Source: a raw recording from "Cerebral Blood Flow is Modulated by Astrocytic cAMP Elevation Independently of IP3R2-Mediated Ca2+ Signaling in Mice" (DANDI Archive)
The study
Astrocytes wrap the brain's blood vessels. The authors ask whether raising astrocyte cAMP with bPAC, a blue-light-driven enzyme, changes vessel diameter in mice, and whether this needs calcium release through IP3R2.

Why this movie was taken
It is one of many recordings, from the comparison group for the bPAC mice; it was not chosen for what it shows. Male, 12 weeks, awake; somatosensory cortex from above, one-photon macroscope. The file's strain note names an Itpr2 mutant line; the caption says only control, so the exact genotype is unsure. Albumin-mScarlet labels plasma, so surface vessels are bright. Left: fluorescence. Right: smoothed change from the first 14 s (grey none, white brighter, black dimmer; ±5.9%). Bright lines along both walls mean widening, dark lines narrowing; one bright and one dark wall is movement. Blue light is on from 14.2 to 15.2 s; dimming of all vessels during it is camera leak. The clip is an excerpt, 0 to 89.4 s, 150 frames about 0.6 s apart, each averaging 3 raw frames. Small sideways shifts were corrected and broad brightness changes divided out; slow, even vessel brightening can come from background bleaching. Scale not recorded.

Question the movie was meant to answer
In a control mouse, do surface vessels change in diameter, position or brightness around or after the blue-light pulse, and if so, where and when?

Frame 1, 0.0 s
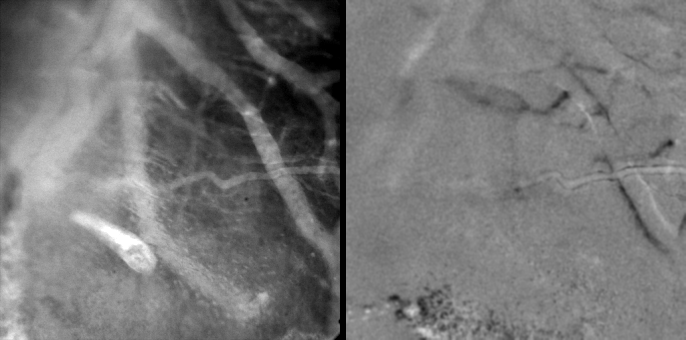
The system is the surface circulation of the somatosensory cortex in an awake mouse. Albumin-mScarlet fills the plasma, so each vessel shows up as its blood column. The broad trunks that converge are probably veins. The slim, winding vessel crossing one of them is probably a pial arteriole, since arteries usually pass over veins and stay narrower. Arteriolar smooth muscle sets diameter and so flow, while veins mostly drain and yield passively. Astrocyte endfeet surround the brain's vessels, and the study asks whether raising their cAMP with bPAC changes that tone. This animal is a control, so the coming blue pulse tests what light, arousal and spontaneous vasomotion do without that drive.

No light has been given yet, but the vessels are not at rest. The thin arteriole brightens along much of its course, but it measures no wider than its average over the first 14 s, so it probably carries more labelled plasma rather than being dilated. The large vein it crosses is dark along one wall and bright along the other. The tissue beside it has barely moved, so blood of different red-cell content running in side-by-side streams explains this better than brain movement. In the close-up, a long patch dims in the tissue between trunks while a streak brightens along one trunk; shifting blood content or focus could explain both. Any later response must exceed this baseline variability.

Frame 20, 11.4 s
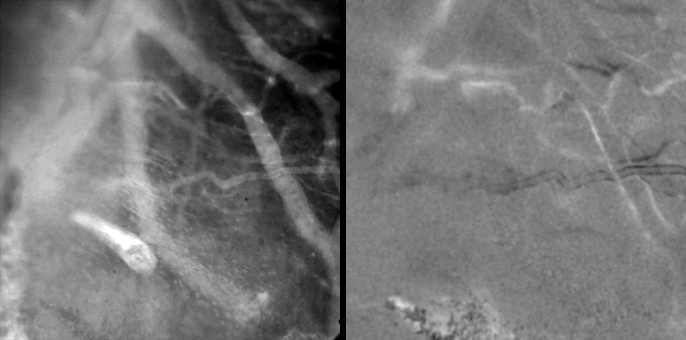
The arterioles are probably undergoing spontaneous vasomotion, still before any blue light. The slim arteriole crossing the vein is slightly wide at 1.2 to 1.8 s and again near 6.0 to 6.6 s, with both walls brightened. It then narrows, and by 10.2 to 11.4 s dark lines trace its walls: it measures about 13% below average beyond the vein and 6% below on the near side. Slow cycles of smooth-muscle calcium and contraction, modulated by arousal and neural activity, typically produce swings over seconds like this, though movement in this awake animal could add to them.

Other vessels change in blood content rather than calibre. A hooked branch and the tributary it joins go from dark to bright across their whole width by 10.2 to 11.4 s, without paired edges, so more plasma and fewer red cells are likelier than a change of tone. Part of the patch in the tissue is an out-of-focus vessel, since a thin vessel-like line brightens there. Faint bright and dark patches drift along the far trunk from the tributary junction outward, so blood in that stretch probably flows away from where the trunks converge. The large vein now brightens along both walls in its lower stretch, consistent with slight widening or more plasma near its walls. A light response must stand out from this ongoing cycling.

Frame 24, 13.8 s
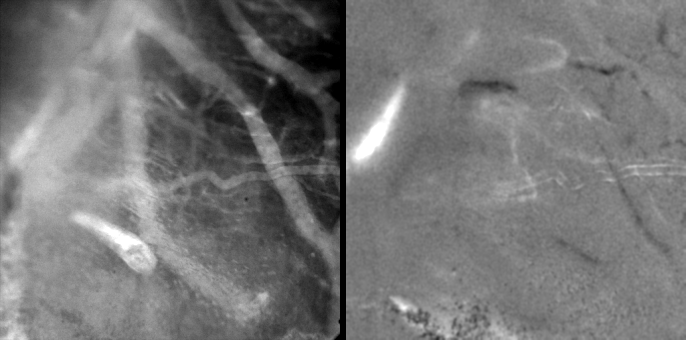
The slim arteriole relaxes again, still before the blue pulse. The dark lines along its walls fade by 12.6 s, and bright paired lines replace them by 13.2 to 13.8 s where it crosses the vein, so it has gone from narrowed to wider than average, by roughly 10% beyond the vein and 5 to 7% on the near side. This probably continues the earlier vasomotion. The crossed vein's lower stretch loses its bright edging and ends with a dark line, suggesting slight narrowing or a redder stream along that wall.

Blood content is changing strongly in the draining vessels. The far trunk brightens at its outer end from 12.6 s, by about 7% at 13.8 s, and the bright front lengthens inward toward the tributary junction. It probably marks plasma-rich blood, with fewer red cells. Because the earlier faint patches drifted the other way, either flow in this stretch has reversed or the boundary between two opposing inflows is moving. A short side vessel, meanwhile, goes from bright to dark across its width, as blood richer in red cells would produce. None of this can be a light response.

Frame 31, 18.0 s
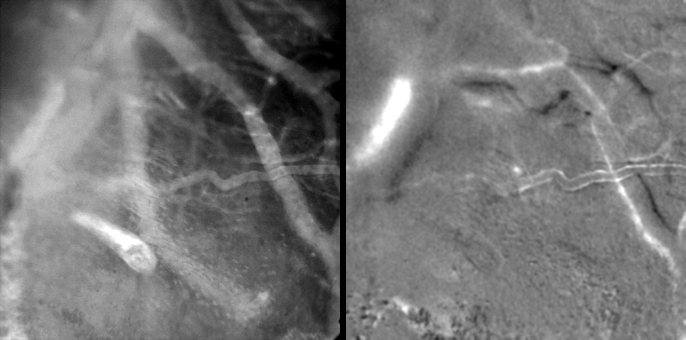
The slim arteriole dilates strongly across the blue pulse. It widens most steeply during the light, reaching about 26% above its early average beyond the vein at 15.6 s and 18% on the near side at 16.2 to 17.4 s. Its paired bright walls are most intense near 16.8 s, as the lumen also brightens, and by 18.0 s it is still about 14% wide. Its smooth muscle is probably relaxing, then regaining tone. Because widening had begun by 13.2 s, light did not start it; spontaneous vasomotion or arousal remains likely. In other work, blue light alone lowered smooth-muscle calcium and dilated surface arterioles in mice without an opsin, leaving veins unchanged [PMC5290324], so an added light effect is possible, and one trial cannot separate them.

The tissue beside the crossed vein shifts slightly from 17.4 s, about 2 s after the light ends, by under a tenth of the arteriole's width, so the mouse probably moved. By 18.0 s the vein's lower stretch is bright along one wall and dark along the other, but the local tissue shift is too small and in the wrong direction to make that pair. Shifting plasma streams fit better. A small winding vessel beside it darkens from 15.6 s across its width, perhaps from more red cells. The far trunk's bright band reaches the tributary junction at about 14.4 s and stays strong beside a dark flank.

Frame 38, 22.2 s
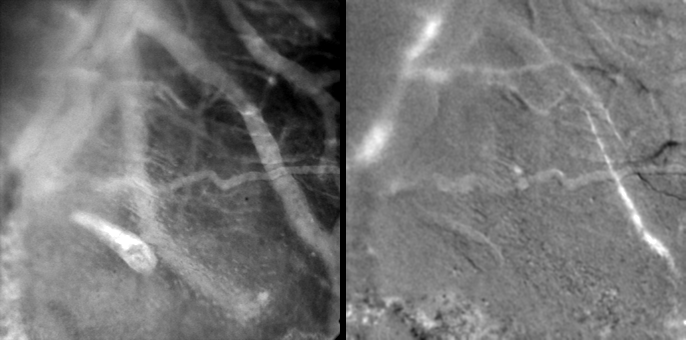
The slim arteriole regains tone and the dilation ends. The near stretch holds about 12% above average until 21.0 s, then falls back within little more than a second; the stretch beyond the vein loses its widening sooner. By 22.2 s, about 7 s after the light, both are near baseline. A dark line on the far side of the vein lies at least partly in a small neighbouring vessel, so it is not good evidence of narrowing. The near stretch now brightens across its whole width instead, which suggests more labelled plasma in the lumen or a focus change. Recovery fits another vasomotion cycle, though a decaying light effect remains possible.

The draining vessels show the changing blood content more clearly. A side tributary loses its bright band by 19.2 s and regains it by 22.2 s. The far trunk's bright band withdraws from the tributary junction from 21.0 s and shrinks back toward its outer end, while a new bright segment appears on the other side of the junction. A shifting boundary between inflows explains this better than the trunk moving. The crossed vein's bright wall dips at 19.2 s, then strengthens. The local tissue shift persists and peaks near 21.0 s, but it points away from the bright wall, so a plasma stream is likelier, perhaps set off by the same movement.

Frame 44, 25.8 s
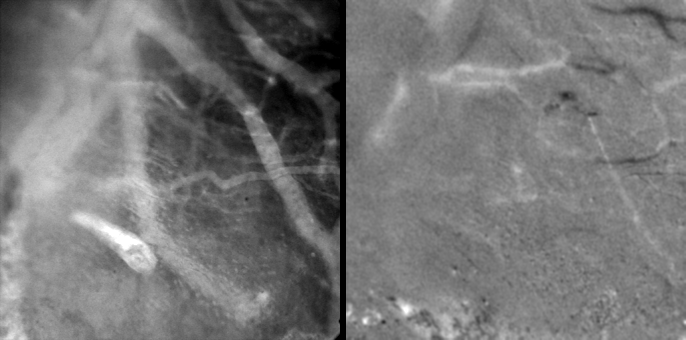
The slim arteriole has settled near its pre-light diameter about 10 s after the pulse. The brightening across its width fades by 24.0 s, returns weakly at 25.2 s and is almost gone by 25.8 s, with no clear paired wall lines, so the earlier dilation has left no lasting change here. A small neighbour beyond the vein turns bright by 24.0 s and dark again by 25.2 s, so its blood content is changing quickly.

The draining network likewise changes too fast for smooth muscle. The crossed vein's bright line nearly vanishes at 23.4 s, is strong again by 24.6 s and fades by 25.8 s. A small winding vessel beside it flips from bright to dark between 23.4 and 24.0 s. Plasma-rich and red-cell-rich blood, carried in unmixed streams, probably explains this. The side tributary's band appears as two parallel bright lines by 25.8 s. They lie along two neighbouring small vessels that both lead to the far trunk, so both probably carry plasma-rich blood now.

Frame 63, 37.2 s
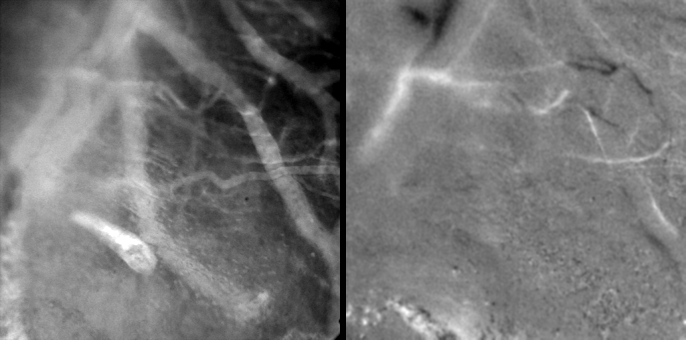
The slim arteriole goes through another small tone cycle, now well after the light. At 28.8 to 29.4 s it is about 10% below average beyond the vein and 6% on the near side, with paired dark lines along its walls. It then relaxes briefly beyond the vein, to about 17% above average at 30.6 s, while the near stretch hardly widens. Faint dark lines return at 33.6 to 35.4 s, mainly on the near side, and it is near baseline by 37.2 s. Spontaneous vasomotion probably explains this, though a late undershoot after the dilation is possible. The two stretches evidently need not change together.

The draining vessels give better evidence for unmixed plasma streams. At 29.4 s the far trunk's streak passes the junction while the side tributary has lost its band, so other inflow must feed it. From 33.6 to 37.2 s bright signal instead runs continuously from the tributary into the trunk's outer stretch, beside dark, probably red-cell-rich blood on the other side of the junction. The crossed vein's line vanishes at 29.4 s, returns at 31.2 s and is dark by 33.6 s, too erratic for wall tone.

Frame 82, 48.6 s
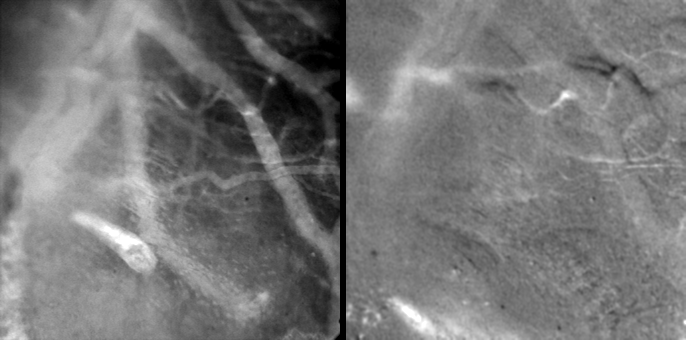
The slim arteriole runs through another tone cycle, 24 to 34 s after the light. It brightens along its whole course at 39.0 s, mostly across its width, and measures no wider than average, so more plasma in the lumen or a focus change is likely. By 43.2 s paired dark lines trace both walls, a clearer sign of constriction: it is about 13% narrow beyond the vein and 8% on the near side. By 46.8 to 48.6 s it is back to baseline or slightly above. Spontaneous vasomotion probably drives this, and its recurrence so late makes light less necessary to explain the earlier swings.

Separate feeders seem to load the draining veins with plasma-rich blood in turn. A hooked branch and the adjoining tributary brighten at 39.0 s. The far trunk's streak almost vanishes at 40.8 s, then runs strongly from beyond the junction at 46.8 s with little tributary signal. A small winding vessel goes from bright to dark and back to bright by 48.6 s. Farther up, two thin vessels running side by side stay dark for most of this stretch. Each dims across its own lumen, so they probably carry blood richer in red cells.

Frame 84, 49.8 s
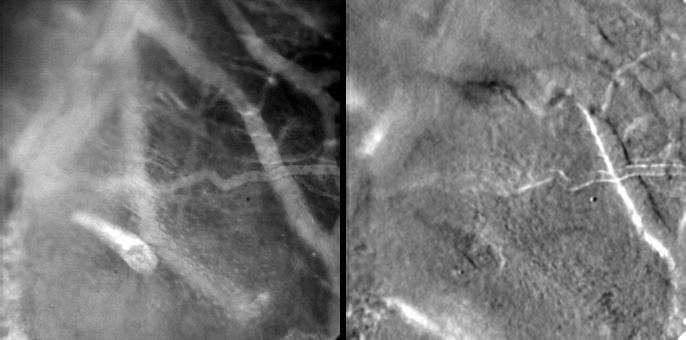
The cortex jolts sideways a little, most likely because the awake mouse moved, about 34 s after the light. From 49.2 s tissue between the trunks shifts by up to about 7% of the arteriole's width and takes on a relief-like texture. Within the same 0.6 s the crossed vein gains a bright line along one wall and a dark line along most of the other. The nearby tissue shifts toward the wrong side, and too little, to produce that pair. A plasma-rich stream along one wall with redder blood along the other is likelier, perhaps released by the same movement. Movement of the vein relative to its surroundings, or slight widening, could add to it.

The slim arteriole dilates at the same time, to about 21% above average beyond the vein and 15% on the near side by 49.8 s, with paired bright walls. In other work, locomotion dilates pial arterioles in somatosensory cortex within about 0.6 s [PMC7556878], so movement or arousal is a natural cause here.

The tributary loses its band as a bright segment appears at the far trunk's outer end, consistent with a change in which inflow fills it.

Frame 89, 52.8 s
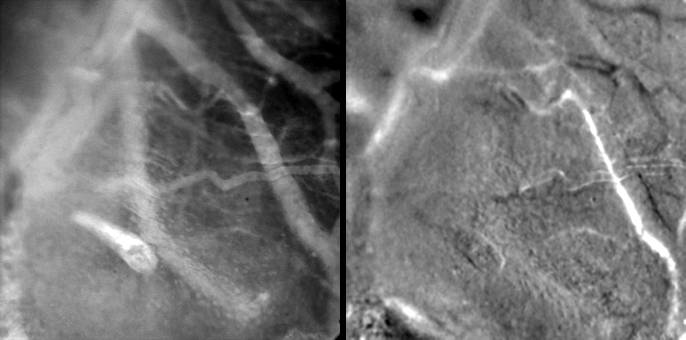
The slim arteriole's dilation passes its peak about 36 s after the light. It stays about 20% wide beyond the vein and 16 to 18% wide on the near side until 51.6 s. By 52.8 s its paired bright walls have faded to faint lines, though both stretches still measure about 10% above average. Its smooth muscle probably relaxed and is now regaining tone, through vasomotion or arousal linked to the movement.

The crossed vein's bright line broadens and extends up to the small winding vessel beside it, which turns from dark to bright by 51.0 to 51.6 s. The line was already strong while that vessel was dark, so the vessel cannot be its only source. The tissue shift continues but points the wrong way for the bright wall, so an unmixed plasma stream remains likelier than displacement. The opposite dark line largely fades by 51.6 s and a faint stretch returns by 52.8 s, so some movement or slight widening may still contribute.

The far trunk's segment peaks around 50.4 to 51.0 s and then narrows into a streak as its bright front creeps toward the junction. The side tributary brightens again from 51.6 s, ending strongest where it joins the trunk, consistent with a fresh plasma-rich inflow.

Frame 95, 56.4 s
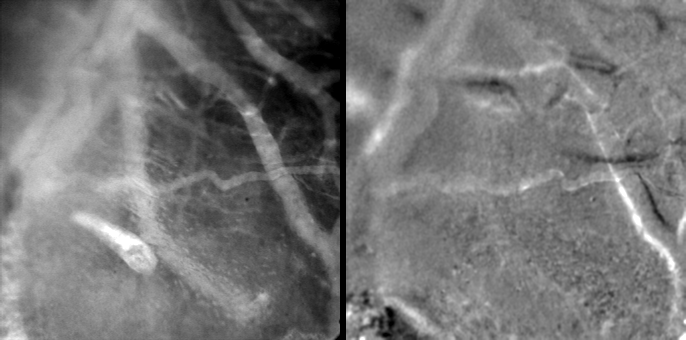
The draining network's plasma-rich inflow shifts again. The small winding vessel stays bright to 54.0 s, then fades, and the upper stretch of the crossed vein's bright line thins and breaks up. The lower stretch stays strong, so the vein's line does not simply follow that vessel. Farther from the vein, a patch near the side tributary brightens at 54.0 to 54.6 s and then darkens along one side. A new red-cell-rich stream could do this, though a small shift is possible. The side tributary's bright band blinks off and on too fast for wall tone.

The vein's lower stretch keeps its bright line, and the opposite dark line returns. The tissue's relief texture weakens by 56.4 s as the displaced tissue moves back, while the bright line persists, so unmixed streams explain this pair better than displacement.

The slim arteriole is back near baseline beyond the vein by 55.2 s, while the near stretch remains about 6% wide. It brightens along its course at 56.4 s, mostly across its width, so more plasma or a focus change probably adds to the residual widening. A small vessel beside it darkens across the vein.

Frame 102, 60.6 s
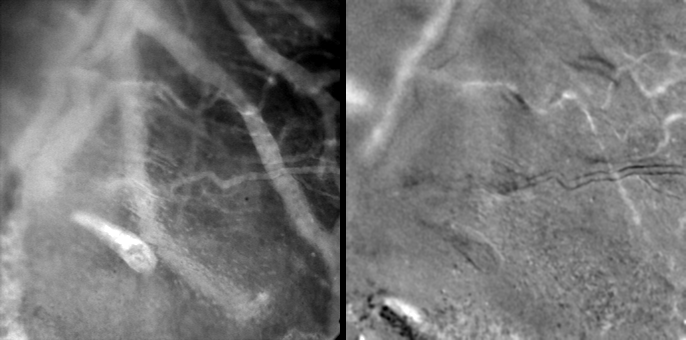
The slim arteriole constricts again, about 42 to 45 s after the light. Its full-width brightness persists at 57.0 s, then fades as dark lines appear beyond the vein at 57.6 s. By 60.0 to 60.6 s paired dark lines trace both walls on either side of the vein, and it is about 20% narrow beyond the vein and 8 to 9% on the near side, the strongest narrowing so far. The stretch beyond the vein narrows first, so smooth muscle there has probably regained tone earlier. With similar narrowing before the pulse and at 43.2 s, spontaneous vasomotion remains the likeliest cause.

The crossed vein's bright line thins to a faint trace, and the opposite dark line largely goes with it by 59.4 s. A fading plasma stream fits; the vein shifting back could add to the paired loss.

The far trunk's plasma supply changes route. Bright signal runs from the side tributary into it at 57.0 to 60.0 s; by 60.6 s that band fades, a separate thin branch brightens, and the trunk's streak extends from beyond the junction.

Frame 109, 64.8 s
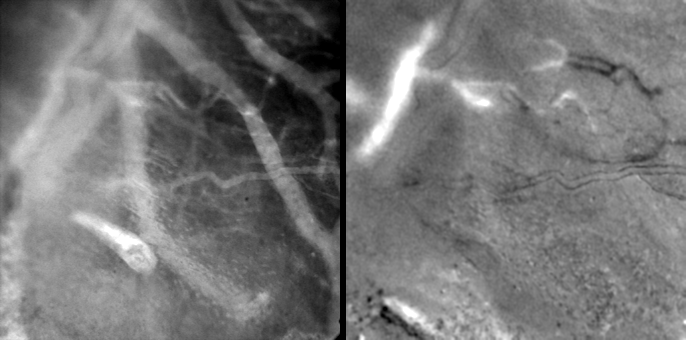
A strong pulse of plasma-rich blood probably fills part of the far trunk, about 46 to 50 s after the light. Its streak nearly disappears at 61.2 s, then grows steadily into a broad, intense band on both sides of the tributary junction by 64.8 s. The side tributary joins it from 62.4 to 64.2 s, then keeps mainly a detached bright segment. Since brightness also extends beyond the junction, the tributary cannot be the only feeder. The band lacks paired edges, which favours changing blood content over dilation, though a focus shift could add to it.

The slim arteriole remains constricted, recovering only from about 20% to 13% below average beyond the vein by 64.8 s. Farther up, two thin side-by-side vessels darken from 61.8 s, each across its own lumen, so they probably carry redder blood; they say nothing about shared tone.

The crossed vein's bright line strengthens at 61.2 to 61.8 s, then shortens until only the small winding vessel beside it is bright, consistent with a brief plasma-rich parcel passing.

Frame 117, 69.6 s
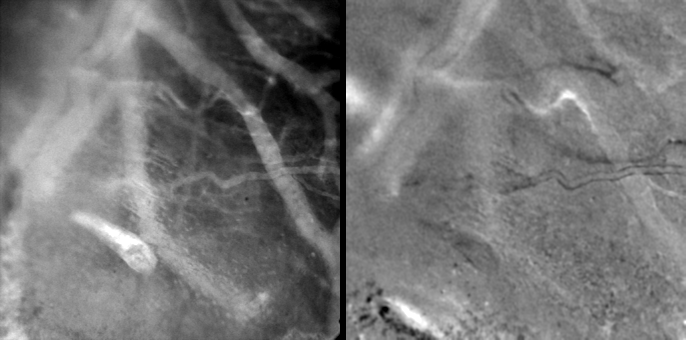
The plasma-rich pulse in the far trunk drains away, about 50 to 54 s after the light. Its band stays strong but thins to 67.8 s, then drops quickly and is only a weak remnant by 69.6 s, mostly in the trunk's outer stretch. The side tributary's bright segment also vanishes between 67.8 and 69.0 s, so both inflows have probably turned richer in red cells.

As this happens, the larger veins brighten weakly across their width, including the crossed vein and the trunk leading to the convergence. Appearing within about 2 s, this is too abrupt for background bleaching; more labelled plasma or a focus change is likelier than dilation, as paired bright walls are lacking. The small winding vessel brightens strongly while the crossed vein's lower bright line stays nearly absent, so the vessel's plasma-rich blood is not passing down that wall.

The slim arteriole relaxes slightly, its paired dark lines faint by 67.8 s, then narrows a little again by 69.6 s. The two thin vessels farther up lose part of their darkening, so their red-cell content has probably fallen.

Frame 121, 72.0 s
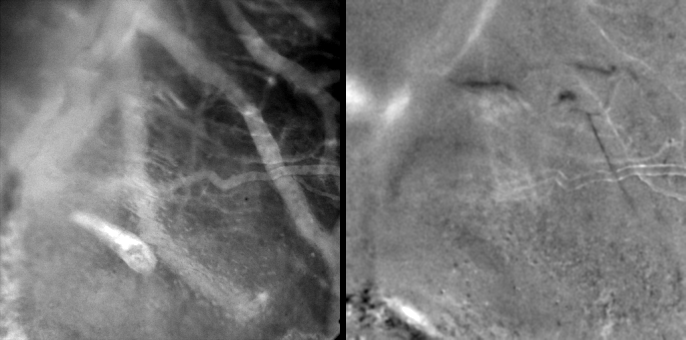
The slim arteriole switches from constriction to dilation within about 2.5 s, some 55 to 57 s after the light. Its paired dark lines fade by 70.8 s, bright wall lines appear beyond the vein by 71.4 s, and they reach the near stretch by 72.0 s, when it measures about 15% above average beyond the vein and 8% on the near side. Smooth muscle there has probably relaxed, with the far stretch leading slightly; thin vessels beside it brighten too, through more plasma or a shared vasomotor or arousal drive. So late a swing is hard to assign to the pulse.

The small winding vessel's plasma-rich inflow ends: it is bright to 70.2 s, then darkens from the end beside the crossed vein toward its far end. The order suggests that its blood moves away from the vein, so it is not feeding it. A dark line runs down the vein's wall on that side at 70.8 s, then thins, probably a separate red-cell-rich stream; opposite bright and dark walls at 70.2 s leave some room for displacement.

The larger veins lose their broad brightening. A branch near the convergence goes from bright to dark, while a bright segment appears in the far trunk near the junction, probably a new plasma-rich inflow.

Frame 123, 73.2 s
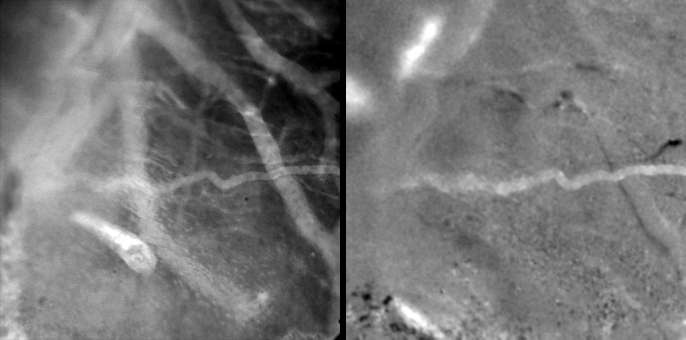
The slim arteriole probably fills with plasma-rich blood about 58 s after the light. At 72.6 s its near stretch brightens across the lumen while the stretch beyond the vein still shows paired bright walls. By 73.2 s the whole course is bright and the wall lines have merged into it. That order hints at flow from the near stretch toward the far one. Neighbours do not brighten with it, so a focus change is unlikely; fewer red cells fits better, together with residual dilation of a few per cent. A small branch beyond the vein darkens, as a neighbour did at 56.4 s.

In the draining network, the far trunk's bright segment near the junction fades as a stronger band forms in a vessel leading toward it, probably fresh plasma-rich inflow. The dark branch near the convergence largely recovers. The crossed vein's lower stretch brightens beside one dark wall, consistent with unmixed streams or slight movement.

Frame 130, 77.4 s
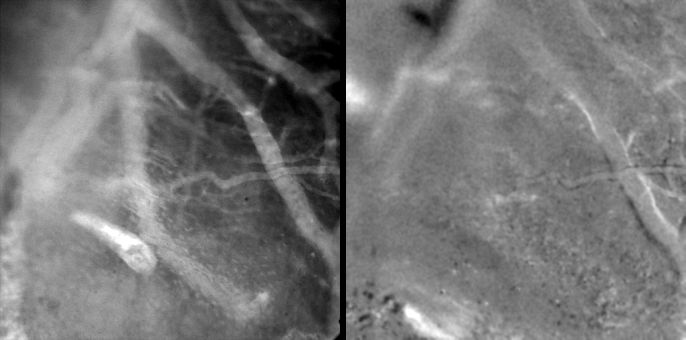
Plasma-rich blood probably travels through the hooked branch and side tributary into the far trunk, about 60 to 62 s after the light. The brightening occupies the hook at 76.2 s, runs along the tributary by 76.8 s, and is reduced to a remnant near the trunk by 77.4 s. This sequence is the best evidence yet for a moving stream. The trunk carries another one: its band returns at 75.6 s, lies mostly in the outer stretch at 76.2 s and fades, while a dark, probably red-cell-rich segment appears behind it.

The slim arteriole loses its full-width brightness by 74.4 s, when it is still about 12% wide beyond the vein, and regains it at 75.6 to 76.2 s as the walls draw in. It then shows dark wall lines and is slightly narrow by 76.8 to 77.4 s, so tone has probably returned.

The crossed vein brightens along both walls at 75.6 s, as smaller vessels sharpen too; brief widening or a focus change could explain this. By 76.8 s one wall is bright and the other dark. The nearby tissue has moved little, and in the opposite sense, so a plasma stream fits better than displacement.

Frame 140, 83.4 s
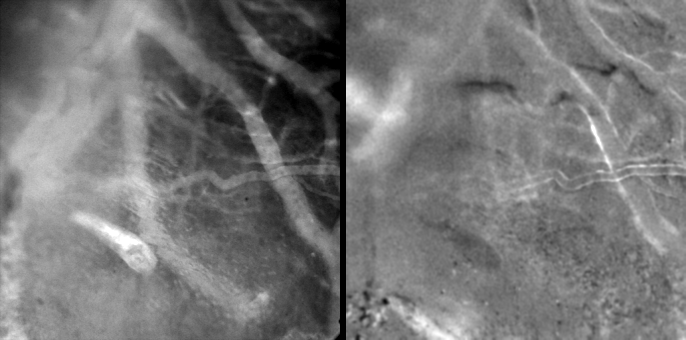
The slim arteriole switches from slight constriction to dilation again, about 67 to 68 s after the light. Its faint dark wall lines persist at 78.6 s, the lumen brightens at 80.4 s, and paired bright walls appear beyond the vein by 82.2 s and along the whole course by 83.4 s, when it is 11 to 17% wider than average. The far stretch leads, as at 72.0 s. Smooth muscle has probably relaxed in another spontaneous vasomotion cycle.

Several feeders supply the far trunk in turn with probably plasma-rich blood. A thin branch brightens first, at 78.6 to 79.2 s; the side tributary peaks at 80.4 s. By 83.4 s the tributary has lost its band and a dark segment, probably red-cell-rich blood, lies in a small vessel just beside it, while the trunk stays bright.

The crossed vein gains a strong line that meets the small winding vessel beside it, bright at 81.6 s. The line persists after that vessel darkens, so it must have another source; it does so without the tissue shift that accompanied the earlier lines, which again argues for a plasma stream. Slight widening may contribute, since the upper opposite wall also brightens.

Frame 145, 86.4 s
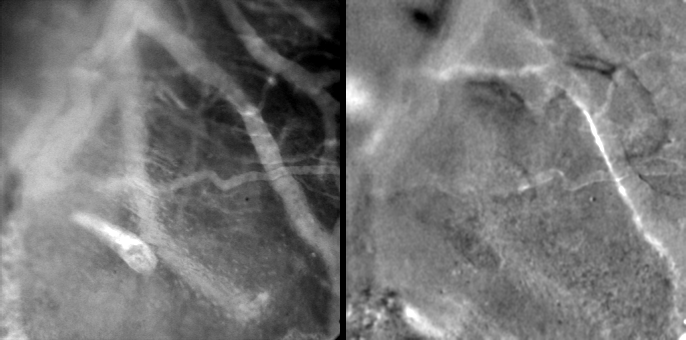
The slim arteriole's dilation subsides about 70 s after the light. It peaks at 84.0 to 84.6 s, about 17% wide beyond the vein and 15% on the near side. Its paired bright walls hold to 85.2 s, merge into weaker full-width brightness at 85.8 s and are almost gone by 86.4 s, when it is only about 5% above average, so smooth muscle has probably regained tone in another vasomotion cycle. Beside it, a dark segment starts beyond the vein at 84.0 to 84.6 s, lies across it at 85.2 s and on the near side at 85.8 s, probably red-cell-rich blood moving along a thin vessel.

The far trunk's plasma-rich band peaks to 85.2 s, then drops abruptly. A fresh inflow brightens the hooked branch at 85.8 s and fills the tributary to its trunk end by 86.4 s, repeating the order at 76 to 77 s. The dark segment persists alongside in its neighbouring vessel.

The crossed vein's line lengthens down one wall as the small winding vessel beside it turns from dark to bright. The vein had its line before that vessel brightened, so they may share a source rather than one feeding the other. Without a matching dark wall, a plasma stream fits better than displacement.

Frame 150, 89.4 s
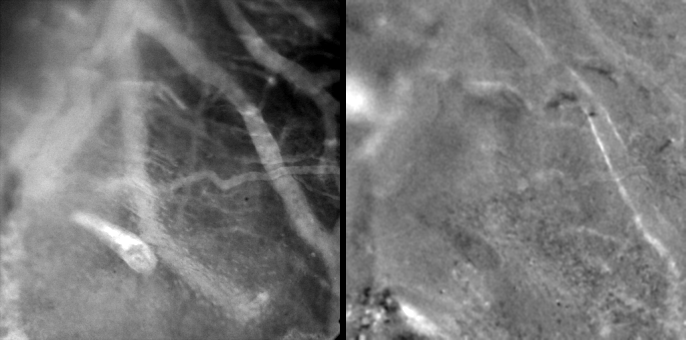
A plug of probably red-cell-rich blood follows the plasma-rich inflow through the side tributary, about 72 to 74 s after the light. The bright band retreats to its trunk end by 87.0 to 87.6 s, as a dark line extends from the thin vessels beyond the crossed vein. The line spans the tributary by 88.2 s, remains mainly toward the trunk at 88.8 s and is largely gone by 89.4 s. This ordered passage supports flow toward the far trunk, whose band also fades. It suggests that this route passes across the vein, so its venous identity is uncertain.

The small winding vessel brightens to 88.2 s, then darkens, and the vein's main bright line thins. A fainter line on the opposite wall makes slight widening possible alongside unmixed streams.

The slim arteriole settles near baseline. Its dilation around the pulse began beforehand, and swings of similar size recur late, so this trial shows no lasting response attributable to light.

